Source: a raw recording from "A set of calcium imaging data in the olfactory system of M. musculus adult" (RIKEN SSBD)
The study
In vivo two-photon GCaMP imaging of the adult mouse olfactory system, from sensory neurons to mitral/tufted cells, comparing activity during nasal airflow (natural breathing, artificial sniffs or continuous flow) and during odors at several dilutions.

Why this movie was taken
It is one trial of a series pairing odors (guaiacol, acetophenone) with continuous or periodic airflow. This trial is guaiacol 1:1000 with continuous airflow in place of sniff pulses (inferred from file labels); the odor itself may be pulsed. The tissue is olfactory bulb, mitral/tufted cells, probably dendrites in glomeruli (inferred). GCaMP variant not recorded. Both panels show the same 509 x 24 µm strip, 0.66 µm per pixel. Top: fluorescence in gray, fixed contrast. Bottom: dF/F against the mean of 47-52 s, blurred over 4 µm: black no change, red +30%, yellow +80%, white +150% or more, blue -25%, cyan -50%. Frames are 0.106 s apart, each the mean of 3 scans, from 47.0 to 68.8 s of a 76 s recording. Odor times are not recorded; onset near 54 s is inferred from other trials of the series. No motion or bleaching correction. The trial was not chosen for its content and may be uneventful.

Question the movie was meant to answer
Does mitral/tufted cell calcium change around odor delivery under continuous airflow, and if so where along the strip, in which direction and with what timing?

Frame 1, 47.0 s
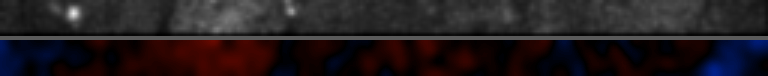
The strip probably crosses several glomeruli of the olfactory bulb, where sensory axons carrying one receptor type release glutamate onto the apical tufts of mitral and tufted cells. These output neurons depolarise, calcium enters through voltage-gated channels and NMDA receptors, and GCaMP brightens, lagging and smoothing the spiking. Periglomerular and short-axon cells restrain both the sensory terminals and the tufts, so an odor can excite one glomerulus while suppressing others. Normally each sniff delivers odor in a pulse and, because many sensory neurons also respond to airflow pressure, imposes a breathing rhythm. Here continuous airflow should remove that rhythm, testing what guaiacol does to the output neurons without it.

At 47.0 s, before the inferred odor onset, the neurons show only modest, uneven resting activity. The brightest broad patch, about 65 µm across and so plausibly one glomerulus's tuft, sits slightly above its own 47-52 s average, while both ends of the strip sit slightly below theirs. The patch may be finishing a spontaneous or airflow-driven calcium rise, although slow drift or tissue movement could give the same offset. The compact bright spot to one side, roughly 10 µm wide, is probably a small cell body or a thick dendrite in cross-section; its steady brightness alone does not show that it is active.

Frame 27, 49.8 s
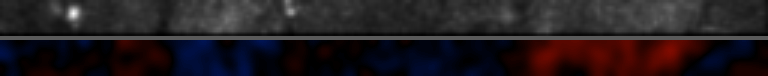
Before the inferred odor onset, two tuft regions are already fluctuating separately, each as a unit. The bright patch suspected at 47.0 s of ending a calcium rise stays mostly above its average until about 48.4 s, peaking near +17% at 47.3 s and dipping briefly in between, then stays mostly below it. A region about 115 µm wide, farther along the strip, does something different: it is slightly up near 47.5 s, lowest at 48.3 s (about -7%), up at 48.8 s, down at 49.3 s and up again, more strongly, at 49.8 s (about +9%).

These changes stop near the anatomical borders of each region, while the compact bright spot and the tufts between the two regions stay steady, so local calcium activity is likelier than drift or tissue movement. In other bulb recordings, sister mitral and tufted cells sharing a glomerulus are synchronised by common sensory input, gap junctions and glutamate spillover, which could explain such glomerulus-wide swings. The second region's repeated rises may reflect spontaneous bursting or airflow-related drive; two rises cannot establish a rhythm.

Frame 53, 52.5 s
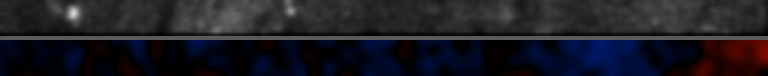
The output neurons keep up brief, glomerulus-sized calcium fluctuations before the inferred odor onset, and a third unit now joins in. The 115 µm region that was high at 49.8 s drops below its average at 50.1 s and again around 50.6 s, rises to about +9% at 51.0 s, falls at 52.0 s, recovers at 52.3 s and is low again at 52.5 s. The bright patch dips most at 50.7-50.8 s (about -12%), then peaks near +10% at 51.0 and again at 51.6 s. Tufts just beyond the far border of the large region brighten at 52.5 s while that region is low, so the border probably separates two glomeruli.

The two regions sometimes move together, dipping near 50.6 s and peaking at 51.0 s, but the patch's later peak is not shared, and across the period they are almost uncorrelated. That suggests local input and intraglomerular coupling more than a shared airflow rhythm. Inhibition between neighbours could explain the opposite signs at 52.5 s, but one coincidence cannot show it. The changes are small, and they set the background any guaiacol response must exceed.

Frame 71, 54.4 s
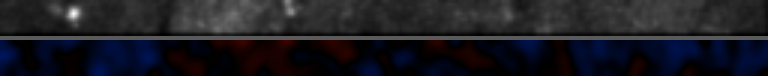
The output neurons show no clear guaiacol response yet around the inferred onset near 54 s; the tufts continue their small baseline swings. The bright patch dips at 52.8 s, rises modestly above its average at 53.5 s, dips again to about -11% at 54.2 s and is near average at 54.4 s. The 115 µm region recovers by 52.8 s, falls at 53.5 s, recovers by 54.0 s, falls to about -7% at 54.2 s and stays weakly low.

Tufts beyond its far border brighten slightly at 53.5 s while that region is low, as at 52.5 s, but across the period the two are uncorrelated. They therefore behave as separate glomeruli with independent input, and nothing here shows inhibition between them. The swings reverse within about 0.3-0.7 s, which fits brief bursts of activity shared within a glomerulus. The dip at 54.2 s is confined to the patch and the 115 µm region while the rest of the strip stays near baseline; it is too brief to call odor-evoked suppression, and it argues against a movement of the whole tissue.

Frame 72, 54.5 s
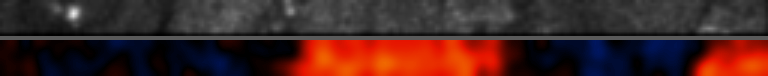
The output neurons now respond strongly, and guaiacol arriving at the nose is the most likely cause. Within one 0.1 s frame, calcium jumps to roughly 30-40% above baseline in two separate groups of tufts: a stretch about 140 µm wide beyond the bright patch, and tufts covering about 45 µm at the far end of the strip. This greatly exceeds the earlier swings. The shared onset points to common sensory input: sensory axons probably release glutamate onto both groups at once, driving a burst of spikes and calcium entry. A valve-related pressure change could also do this: in companion trials of the same field, the stretch follows artificial sniffs without odor and also fires once when acetophenone arrives.

The borders are sharp, and the compact spot, the bright patch and the tufts between the two active groups barely change, so tissue movement is a poor explanation. Adult mouse glomeruli have a median effective diameter of about 78 µm (PMC12686850), so the wider stretch may hold one large glomerulus or two. The silent tufts are only slightly below average, within earlier fluctuations, so lateral inhibition is not shown.

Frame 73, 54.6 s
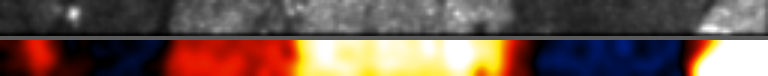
Guaiacol's probable excitation is growing steeply and recruiting more output neurons. In about 0.1 s, calcium in the wide 140 µm tuft stretch climbs from roughly +40-50% to over +100%, and the far-end tufts reach about +150% or more. This is consistent with continued sensory glutamate release and sustained spiking, with GCaMP still catching up.

The bright patch, silent one frame ago, now rises roughly 30% across its whole width, as does a roughly 20 µm spot near the compact bright spot, which itself stays steady. The patch is therefore a late, weaker responder, probably because its receptor is less sensitive to guaiacol or inhibition restrains it more. Spread light from the neighbouring stretch is unlikely: the patch's rise is even and sharply bounded, and the tufts on the stretch's other side do not brighten.

Those tufts, the 115 µm region, are now more evenly below average. Periglomerular or short-axon inhibition could be starting, but the dip is small and the region was already low before the response.

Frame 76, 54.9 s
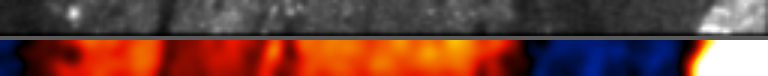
The output neurons' responses are already diverging: some tufts shut down fast while a new group joins in. Calcium in the 140 µm stretch holds above +100% until 54.7 s, then falls to about +45% by 54.9 s. The bright patch peaks near +65% at 54.7 s and falls to about +20%. The drive was therefore a brief burst, not the sustained spiking suggested earlier, and this GCaMP must decay quickly.

A region around and beyond the compact spot, near baseline at 54.6 s, starts rising at 54.7 s and reaches about +40% at 54.9 s while its neighbours fall; the spot itself changes much less. This is probably a separate glomerulus with weaker input or delayed release from inhibition.

The far-end tufts stay at or above +150%, where the dF/F display saturates, but their fluorescence peaks at 54.8 s and has begun to fall. All groups may therefore be following the end of one common pulse of input, with the far-end tufts simply starting from a higher peak. Periglomerular inhibition, differing between glomeruli, could also shape the fall. The 115 µm region stays about 10% low, which makes suppression more plausible.

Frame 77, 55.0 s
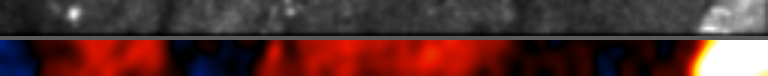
The first burst is ending in the output neurons, the far-end tufts included. Calcium in the 140 µm stretch roughly halves again in 0.1 s, to about +20-25%, and the bright patch falls from about +20% to just below baseline. Such rapid falls suggest that calcium entry has largely stopped and the sensor is catching up. The patch's slight undershoot could mean active inhibition, but it is no larger than earlier fluctuations.

The late group around the compact spot also declines, to about +25%, so its response was delayed but brief. The far-end tufts still exceed the +150% dF/F limit, but their fluorescence above baseline has fallen by about a quarter from its 54.8 s peak. They share the decline and stay high mainly because they rose further, perhaps with somewhat longer drive.

The 115 µm region recovers from about -10% to near baseline as its neighbours quieten. This fits brief lateral inhibition lifting with their activity, but a similar-sized spontaneous swing would look the same, and sustained suppression is now less likely.

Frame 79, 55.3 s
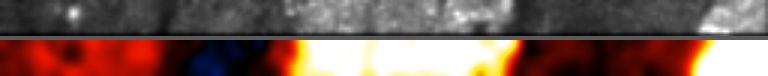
The output neurons in the 140 µm stretch fire a second, stronger burst. Calcium there decays to about +20-25% at 55.0-55.1 s, then climbs to roughly +145% within one frame, a larger step than in the first burst. The two starts are about 0.6 s apart. Renewed sensory glutamate release would explain this, from pulsed odor or residual breathing drive; bursting by external tufted cells within the glomeruli is another possibility. The stretch showed no such bursts during the seconds of continuous airflow before the odor, which counts against breathing alone. Two bursts do not yet establish a rhythm.

This full recovery makes lasting depression of sensory synapses unlikely. A fast, reversible brake or intermittent input fits better.

The far-end tufts also fall and rise again in step with the stretch; their fluorescence shows this even though dF/F is near its display limit. The bright patch stays near baseline, but it also joined the first burst late. Tufts around the compact spot rise modestly again, to about +25%. The 115 µm region is slightly above baseline beside this stronger burst, which weakens the lateral-inhibition reading, although inhibition could still lag.

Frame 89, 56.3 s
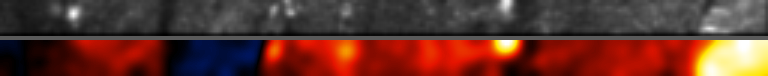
The output neurons now fire regular bursts. In the 140 µm stretch, calcium peaks near the +150% display limit at about 55.3 s, falls to about +30% by 55.7 s, returns to the limit at 55.9 s and drops to about +25% at 56.3 s. With the first burst this makes three peaks about 0.6 s apart, despite continuous airflow. The stretch showed no such rhythm before the odor. In companion trials of this field with one artificial sniff every 0.6 s it follows that rhythm even without odor, so odor delivered in pulses at the same interval explains the bursts better than residual breathing.

The far-end tufts rise and fall in step, dipping to about +125% at 55.8 and 56.3 s. Tufts around the compact spot peak about 0.15 s after the stretch, again suggesting weaker or delayed input. The bright patch joins weakly and late, reaching about +15-18% at 55.5 and 56.1 s and dipping below baseline between.

The 115 µm region does the opposite, brightening to about +20% at 55.7-55.8 and 56.2-56.3 s as the active groups fall. Inhibition driven by each burst would do this. Breathing movement fits poorly, because the beat appeared only with the odor and the tissue does not shift in the plane with it, though slight depth movement is not excluded.

Several spots about 10-15 µm wide stay bright at 56.3 s; these are probably cell bodies or thick dendrites that clear calcium more slowly than fine tufts.

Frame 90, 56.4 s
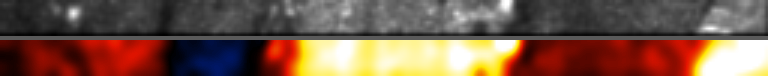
The output neurons start a fourth burst, and both strongly responding groups take part. In the 140 µm stretch, calcium jumps from about +25% to roughly +125% in 0.1 s, while the far-end tufts recover from their dip to near the display limit. Renewed sensory glutamate release to both groups probably drives this. The shared timing favours a common drive over external tufted cells bursting independently in each glomerulus. Burst starts are now 0.63, 0.60 and 0.58 s apart, a regularity expected of a timed stimulus such as pulsed odor. Elsewhere, mouse mitral and tufted cells follow odor pulses much faster than this (PMC9145232).

The bright patch is about 5% below baseline here. It gave its largest response to the first burst and only small, delayed rises after the second and third, so inhibition or adaptation may be holding it down.

Tufts around the compact spot are near +20%, consistent with their later peaks. The 115 µm region slips slightly, to about +17%, again moving against the stretch, as burst-driven inhibition would predict.

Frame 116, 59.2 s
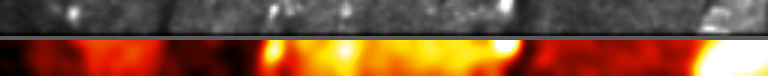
The output neurons fire five more bursts, almost 5 s into the response, without adaptation in the 140 µm stretch. Calcium there reaches the display limit at about 56.5, 57.1, 57.7, 58.3 and 58.9 s, falls to about +30-45% between, and is falling again, through about +70%, at 59.2 s. The 0.6 s interval scarcely varies, so a regular external drive, probably odor pulses renewing sensory glutamate release, explains this better than breathing or intrinsic bursting.

The far-end tufts now drop clearly out of saturation between bursts, to roughly +85-100%, and recover with each one. Their fluorescence peaks about 0.06 s after the stretch and shrinks slightly from burst to burst, so sensory input or the tufts may be adapting mildly there.

Tufts around the compact spot follow about 0.15 s late, and the bright patch rises weakly to about +5-17% after each burst.

The 115 µm region sinks to about +3-15% at or just after each stretch peak and climbs to about +26-32% in the gaps, on a level that creeps upward. Rhythmic inhibition fits the phase. A dendrite-like process in the region remains visible in the same place during both peaks and gaps, and a second guaiacol trial of this field shows the same opposition, so breathing-related depth movement is an unlikely main cause. The upward creep suggests slow excitation beneath the inhibition.

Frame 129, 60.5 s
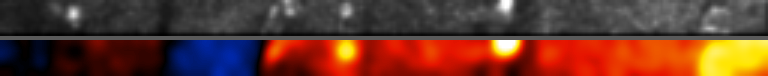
The output neurons fire two more full bursts, still without fading about 6 s into the response. In the 140 µm stretch, calcium falls to about +40% at 59.3 s, reaches the display limit at 59.5 s, drops to about +35% by 59.9 s, peaks again at 60.1 s and returns to about +30% by 60.5 s. The interval is unchanged at about 0.6 s, so the drive keeps its pace. The far-end tufts share every trough but fall only to about +80-95%, which favours common rhythmic input, probably pulsed odor. Tufts around the compact spot stay above +40% at 60.3 s while the stretch already falls, keeping their lag.

The bright patch rises to about +15% shortly after each burst and dips about 7-12% below baseline between bursts, like a weakly driven follower. The 115 µm region does the reverse, sinking to about +15% just after each stretch peak and reaching about +35% at 60.5 s. Inhibition driven by each burst would explain its phase. A slow excitation unmasked in the gaps could supply the rest.

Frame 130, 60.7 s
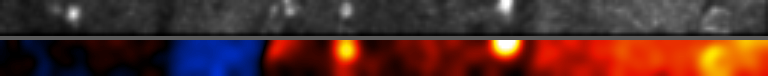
The output neurons are sinking into their deepest trough since the response began, because an expected burst has not come. Ten bursts had started at a steady 0.6 s interval, and the next was due at about 60.55 s. Instead calcium in the 140 µm stretch falls from about +30% to about +15%, and the far-end tufts slip from about +80% to +50%. Tufts around the compact spot also return to baseline. The shared fall after so regular a series suggests that the common sensory drive, probably pulsed guaiacol, has just ended and calcium is being cleared; one missed beat cannot exclude a brief pause.

The bright patch stays near -14% and the 115 µm region near +30%, so both hold about the level they had between bursts.

Two spots within and bordering the stretch, each 10-15 µm wide, remain at about +85% and near the display limit. This supports slower calcium clearance in cell bodies or thick dendrites than in fine tufts, although separate continued firing is possible.

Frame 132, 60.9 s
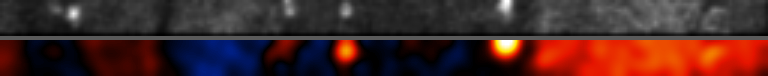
The output neurons in the 140 µm stretch have now shut off, reaching their average of 47-52 s for the first time since 54.5 s. Their calcium falls from about +15% to within a few percent of zero, about 0.7 s after the last peak and beyond the steady 0.6 s interval of the bursts. The far-end tufts fall too, from about +50% to +30%. Rhythmic sensory input has probably stopped in both, which favours the end of the odor over an ordinary trough.

A ring about 18 µm across dims with the far-end tufts. It is probably a tufted or other juxtaglomerular cell body with GCaMP excluded from its nucleus, so that signal is not purely tuft.

The spot within the stretch decays smoothly from about +85% to just under +60%, supporting slow clearance over continued firing; its bordering neighbour is still above +100%.

The 115 µm region stays near +35% now that the bursts have stopped. Burst-driven inhibition can explain its earlier rhythmic dips but not this raised level, which looks like a slow calcium elevation released from those dips. A held depth shift is less likely, because the compact spot keeps its brightness. The bright patch, near -8%, may have lost part of its resting drive.

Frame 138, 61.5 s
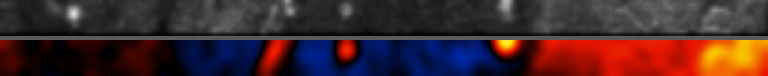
Sensory drive has probably not stopped everywhere, because the far-end output neurons burst again without the 140 µm stretch. Far-end calcium climbs from about +30% at 60.9 s to about +100% at 61.1-61.2 s, with the brightest parts near +130%, then decays more slowly to roughly +57% by 61.5 s. The ringed cell brightens with it. This burst is less than half the size of the earlier ones by fluorescence and comes about 1 s after the last, off the 0.6 s beat. The stretch instead sinks to about 7% below baseline, so the shared bursting has broken. A second guaiacol trial of this field shows the same lone burst at 61.3 s, so it is reproducible; residual guaiacol at a sensitive glomerulus, or a rebound after odor ends, could cause it. Companion acetophenone trials lack it, which argues against airflow alone. The stretch's undershoot may reflect inhibition or lost resting input.

The bright patch returns to baseline around 61.2 s and dips again, while the 115 µm region stays near +25-30%; it probably holds a real, slow calcium rise.

A dendrite-like streak beside the patch brightens abruptly at 61.5 s; firing fits, though movement into focus is possible.

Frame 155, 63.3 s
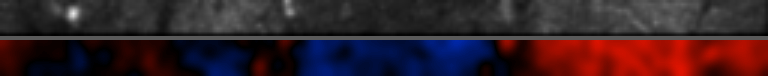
The output neurons are now winding down, with no clear new burst in either strongly driven group, so guaiacol delivery has probably ended. The far-end tufts brighten slightly to about +60% at 61.8 s, then decline to about +35% by 62.3 s and +18% by 63.3 s. That slow tail suggests residual odor or weak asynchronous firing in a sensitive glomerulus, with slow calcium clearance from the ringed cell adding to it.

The 140 µm stretch stays about 7-11% below its pre-odor average for nearly 2 s. This looks like a true after-suppression, because the compact spot is steady and companion trials repeat it: where periodic airflow drives the stretch, its signal falls about 40% below average just after guaiacol. Lost resting input, lingering inhibition or spike-triggered hyperpolarisation could cause it. In other work, suppressed mitral and tufted calcium nearly always came with reduced glutamate input (PMC8059884), which favours the first.

The spot within the stretch decays to baseline by about 62.6 s and its bordering neighbour falls from about +60% to about +15%, strongly supporting slow clearance.

The streak beside the patch peaks at 61.6 s, fades within about 0.4 s and returns weakly near 62.5 s, as brief calcium transients would, though movement through focus is possible. The 115 µm region stays near +20-30%, outlasting the bursts.

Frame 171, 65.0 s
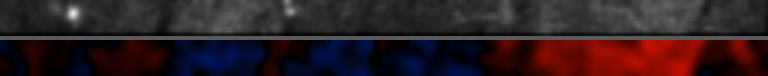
The output neurons keep returning toward rest, with no full burst in either strongly driven group, which fits an ended odor. In the far-end tufts, a spot about 15 µm wide rises to roughly +40% at 63.6 s and then fades unevenly. The group as a whole falls from about +20% to about +6% by 65.0 s. This is probably a weak last discharge of one cell or thick dendrite, or its movement through focus, rather than renewed glomerular drive.

The 140 µm stretch recovers partly, from about -7% to -3%, so its after-suppression is fading, as returning resting input or waning inhibition would predict.

Tufts around the compact spot rise briefly to about +12% at 63.9 s, and the bright patch rises to about +8% at 64.0-64.1 s and again at 64.5 s before dipping at 64.7 s. These are the size of the patch's swings before the odor, so spontaneous activity has resumed. The 115 µm region peaks near +30% around 64 s and is near +18% at 65.0 s. The process within it keeps its place and a second guaiacol trial also leaves the region raised, so a slow calcium elevation explains this better than a focus shift.

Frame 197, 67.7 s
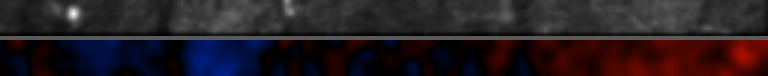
The output neurons fire no new burst in either strongly driven group, and the system is nearly back at rest. The 140 µm stretch recovers from about -4% to baseline by 66.8 s and stays there, so its after-suppression has faded about 6 s after its bursts stopped. That gradual return fits resumed resting input or waning inhibition.

The 115 µm region wavers between about +11% and +18% through 67.0 s, then falls to roughly +6-10% by 67.7 s. Its slow elevation, which outlasted the odor by several seconds, is therefore fading. Its fibres and the process at its far border were visible in the same places before the odor, so nothing points to a lasting change of focus.

The bright patch touches baseline at 65.4, 66.1 and 67.5 s and otherwise stays about 5-11% low. That mild deficit persists as the region falls, so the two are governed separately; lost resting input could explain the patch.

In the far-end tufts, a spot about 15 µm wide rises at about 67.0 s, fades, and is near +20% at 67.7 s. This is probably one cell or process firing weakly or moving into focus, not glomerular drive.

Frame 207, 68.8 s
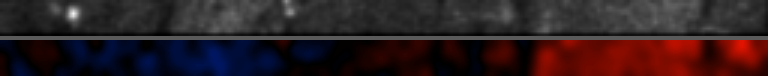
The output neurons of the 115 µm region show a brief rebound on top of their fading slow elevation. Their signal wavers between about +3% and +9%, reaches its low at 68.5 s, then climbs across the full width to about +16% by 68.8 s, stopping sharply at the border. The size and speed of this rise resemble the region's swings before the odor, so spontaneous synchronised activity within one glomerulus is plausible. The bright patch becomes less negative at 68.7 s and then slips again, showing no consistent opposition to the region.

The spot in the far-end tufts fades by 68.0 s and returns to about +20-25% at 68.6-68.8 s. One cell or process probably fires weakly there, or moves into focus.

The 140 µm stretch stays near baseline, so these changes are not a renewed guaiacol response. Strong excitation remains confined to the earlier bursts, leaving small, local fluctuations.

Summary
Each glomerulus pools sensory axons carrying one receptor type, and these excite the tufts of its mitral and tufted cells, whose calcium GCaMP reports. From 47 to 54.4 s the tufts made only small, local fluctuations. At 54.5 s two separate groups fired together, a stretch about 140 µm wide and the far-end tufts, exceeding +100% by 54.6 s. Ten bursts followed at a steady 0.6 s interval, the last peaking at 60.1 s, without fading in the stretch. Tufts around the compact spot followed each burst about 0.15 s late. The bright patch responded strongly only to the first burst and weakly to the rest, while the 115 µm region sank with each burst and climbed between them on a slowly rising level. The stretch reached baseline at 60.9 s, stayed 7-11% below it until about 63.3 s and recovered by 66.8 s. The far-end tufts burst once more alone at 61.1 s and decayed slowly. The 115 µm region's elevation, near +30% at 61-64 s, faded to small swings by 68.8 s. Pulsed sensory glutamate release, shaped by local inhibition, probably produced this pattern.

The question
Yes for this trial, with limits on cause. Calcium rises in selected glomeruli near the expected onset: the 140 µm stretch and far-end tufts from 54.5 s, the bright patch from 54.6 s, and tufts around the compact spot from 54.7 s. The 54.6 and 56.4 s frames show the sharp borders, and 60.9 s the stretch's return to baseline. Decreases are smaller: rhythmic dips in the 115 µm region and an undershoot of the stretch after 61 s. The compact spot stays comparatively steady, and a second guaiacol trial of the same field repeats the bursts, undershoot, slow rise and late far-end burst, so movement is an unlikely cause. With acetophenone under continuous airflow the stretch fires only at onset and the 115 µm region bursts instead, so the pattern depends on the odor. Odor times were not recorded and no air-only trial was seen, so latency is unknown, and the first burst of the stretch alone could be partly a pressure effect.

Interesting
1. The bursts keep a 0.6 s beat despite continuous airflow. The beat is absent before and after the odor and matches the artificial-sniff interval of companion trials, so odor was probably pulsed at that pace; residual breathing is unlikely. I am certain of the rhythm, fairly confident of its source. Record valve timing and odor concentration, then deliver steady odor in steady air.

2. The 115 µm region falls with each burst of its neighbours yet rises slowly and stays raised for seconds after them. Burst-driven inhibition over a slow excitation could do both. The phase and the repeat in a second trial are clear, the mechanism is not. Image glutamate and calcium together in this region, then block GABA receptors locally.

3. After the shared bursts ended, the far-end tufts fired alone at 61.1 s while the stretch sat below baseline. The far-end glomerulus may be more sensitive to residual guaiacol, and the stretch may have lost resting input or be held down by inhibition. The split is clear and repeats, its cause is not. Compare dilutions while imaging sensory axons.

